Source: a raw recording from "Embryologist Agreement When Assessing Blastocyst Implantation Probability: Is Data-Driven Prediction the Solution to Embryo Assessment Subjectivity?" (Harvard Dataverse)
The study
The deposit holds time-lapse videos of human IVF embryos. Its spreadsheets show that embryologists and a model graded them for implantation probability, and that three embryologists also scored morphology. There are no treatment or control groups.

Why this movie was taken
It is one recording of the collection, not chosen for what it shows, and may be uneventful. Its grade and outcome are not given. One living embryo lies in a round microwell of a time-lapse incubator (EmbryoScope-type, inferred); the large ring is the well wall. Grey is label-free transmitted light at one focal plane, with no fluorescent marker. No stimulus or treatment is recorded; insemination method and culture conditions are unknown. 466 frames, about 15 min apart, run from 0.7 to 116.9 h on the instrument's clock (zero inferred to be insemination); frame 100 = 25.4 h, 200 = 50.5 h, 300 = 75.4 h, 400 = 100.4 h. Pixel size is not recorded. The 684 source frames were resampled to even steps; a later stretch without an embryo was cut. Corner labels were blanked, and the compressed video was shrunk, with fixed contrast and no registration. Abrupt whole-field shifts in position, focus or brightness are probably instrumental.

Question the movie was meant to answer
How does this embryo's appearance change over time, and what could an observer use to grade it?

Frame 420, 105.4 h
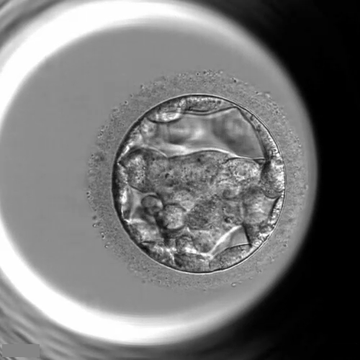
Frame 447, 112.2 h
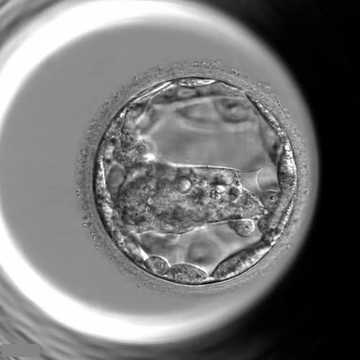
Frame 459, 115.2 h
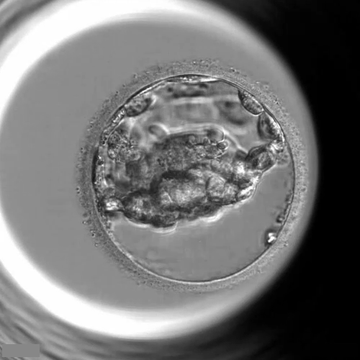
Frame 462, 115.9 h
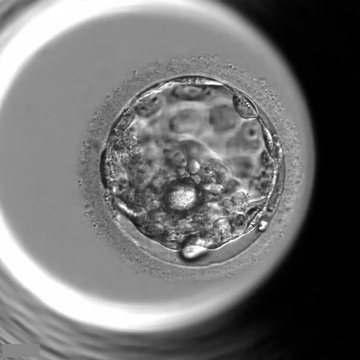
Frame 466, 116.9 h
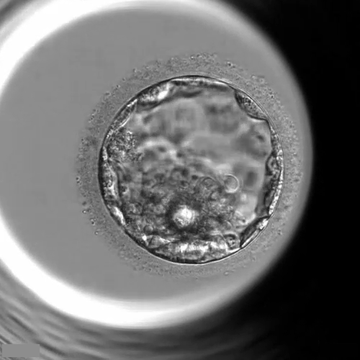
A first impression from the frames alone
Collapse turns a two-cavity blastocyst into one with a single visible cavity. Seen: at 110-113 h the inner cells form a band between an upper and a lower cavity. After the collapse the lower cavity does not return by 116.9 h, and the granular mass lies against the lower wall with one large cavity above. Inference: fluid loss may let inner cells contact the wall and re-adhere, so refilling follows a different geometry. Collapse could then be a reset that ends with one cavity, not only a setback. Rotation of the embryo, or a lower cavity hidden outside the plane, could look similar.

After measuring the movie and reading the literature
Collapsed human embryo shows one cavity, film ends
One human embryo with two visible fluid spaces collapsed and showed only one while refilling, but the second space was already shrinking beforehand and the film stops too soon, in a single focal plane, to say it is gone or that the collapse removed it.

A human blastocyst fills by pumping fluid into spaces between its cells, and often collapses abruptly and refills. The first reader saw a two-cavity embryo collapse and refill with one, and suggested collapse had reset its layout. That needs other focal planes, later frames and several such collapses. None is available: there is 1 event in 1 embryo, and 0 of 3 other movies repeat it.

What was seen is right. From about frame 420 to 458 a band of cells, continuous with the granular inner mass, lies between an upper and a lower cavity. Between 458 and 459 the lower wall pulls away from the zona, the lower cavity disappears, and the upper falls from about 10,900 to 2,800 px. By frame 466 the upper has regained about 8,200 px, the mass lies against the lower wall, and no lower cavity is visible. Wall cells keep their bearing to within two degrees, so rotation in the plane is not the cause.

The interpretation is not supported. The change began before the collapse: from frame 444 to 458 the lower cavity fell from about 3,800 to 1,600 px while the upper nearly doubled (same trend). A third pocket merged with the upper cavity at 448-450 without a collapse. A small contraction at 431 left both cavities in place. After an earlier, larger collapse at 407, a lower cavity appeared within about 2.8 h, whereas only 1.75 h follow the second, with about 0.62 of the former volume regained on a rough estimate.

Several results go the other way. No clear lower cavity was visible just before the collapse at 407, so that event does not show a pair surviving. At frame 430, with a similar fitted radius to frame 466, a lower cavity was visible. In FFDW_73 a small lower pocket was lost around a small contraction at frame 425. Inner cells do touch the wall after collapse, though contact is not adhesion.

Both spaces lost fluid in the same 15 minutes, which suggests a connection, but this is inference; a single plane cannot show whether they were separate, joined, or whether one persists out of view. Resampling and compression could not have produced the gap or the recovery, but the cut at removal limits what can be said.

The record mentions neither collapse nor cavities, and its paper was not found. Published work describes rapid collapse with re-expansion mostly within 3 h, suggests collapse can split the inner mass, and models lumens coarsening to one. I judge this an ordinary collapse during cavity redistribution, cut off early.

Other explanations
1. First reader's view: collapse lets inner cells re-stick to the wall and refilling ends with one cavity (about 20%). For: contact at 459-466; no lower cavity at matched size; FFDW_73 loses a small pocket near a small contraction. Against: 1 usable event only; the lower cavity was already shrinking; a small contraction at 431 kept both; a second cavity formed after the collapse at 407; contact is not adhesion; 1.75 h follow-up. 2. A lower cavity persists or returns outside the focal plane (about 15-20%, may coexist with the others). For: one plane only, large bright bodies of uncertain nature at 459-466. Against: none visible in the plane where it had been. 3. Rotation in the plane (under 3%): wall cells stay in place. A tilt out of the plane is less well excluded (about 5%). 4. One continuous cavity cut twice by the focal plane (about 35%, overlaps with the best explanation). For: joint loss, thin strands where the band meets the right wall at 450-453. Against: the two parts changed size in opposite directions. One plane cannot settle it. 5. Instrument, resampling or compression artefact (under 2%): nearest-frame resampling could hide minutes within the 15-min step but cannot create the gap under the zona or the smooth recovery over 459-466; field drift is small. The cut at 116.9 h is where the embryo was apparently taken out, and it does limit the claim.

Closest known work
Nearest: PMC11247853 (opened, passages): human blastocyst collapse in time-lapse; trophectoderm leaves the zona, area falls fast, most re-expand gradually within 3 h. Same event; cavity number is not in the passages read. PMC11532623 (opened, passages): review saying that collapse and re-expansion can potentially separate the inner cell mass (citing Payne 2007, Mio and Maeda 2008) and that multipoint cavitation can split loose inner cells. Same idea that collapse rearranges inner cells; the outcome differs. PMC8445475 (opened, passages): theory, based on mouse, that connected lumens coarsen or merge into one blastocoel; same kind as the trend before collapse, at the scale of microlumens. PMC10546075 (opened, passages): meta-analysis of collapse and prognosis; cites Togashi 2015 in mouse, aberrant inner cell mass behaviour with frequent collapses (PMC4491087 tried, not available). PMC10366360 and PMC9366165 (opened, passages): cytoplasmic strings from inner cell mass to trophectoderm, citing Ebner 2020 linking strings to collapse; strings, not a thick band. Left as new: one example of two visible cavities becoming one across a collapse, with the loss starting beforehand.

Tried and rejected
Automatic circle fit: follows the zona rather than the embryo in 459-461 and misfits 462-464 and probably 396, so outlines at 458-466 were drawn by hand. Smooth-texture detector for the lower cavity: failed its positive control at 418-434 and 458, so its zeros after collapse were not used. Line profiles over time show the band, both collapses and a small step at 431 but give no numbers used. Frame-to-frame change as a collapse detector: finds 407 and 459 in the main movie and 406 in HKHG_427, but also responds to cell movement, so it was only used to choose frames. The bright body at 460-466 as a leftover lower cavity: cannot be told from an out-of-focus cell or bleb. My first statement that FFDW_73 reached one cavity without contraction was dropped after viewing every frame. Searches for cavity number after collapse found none.

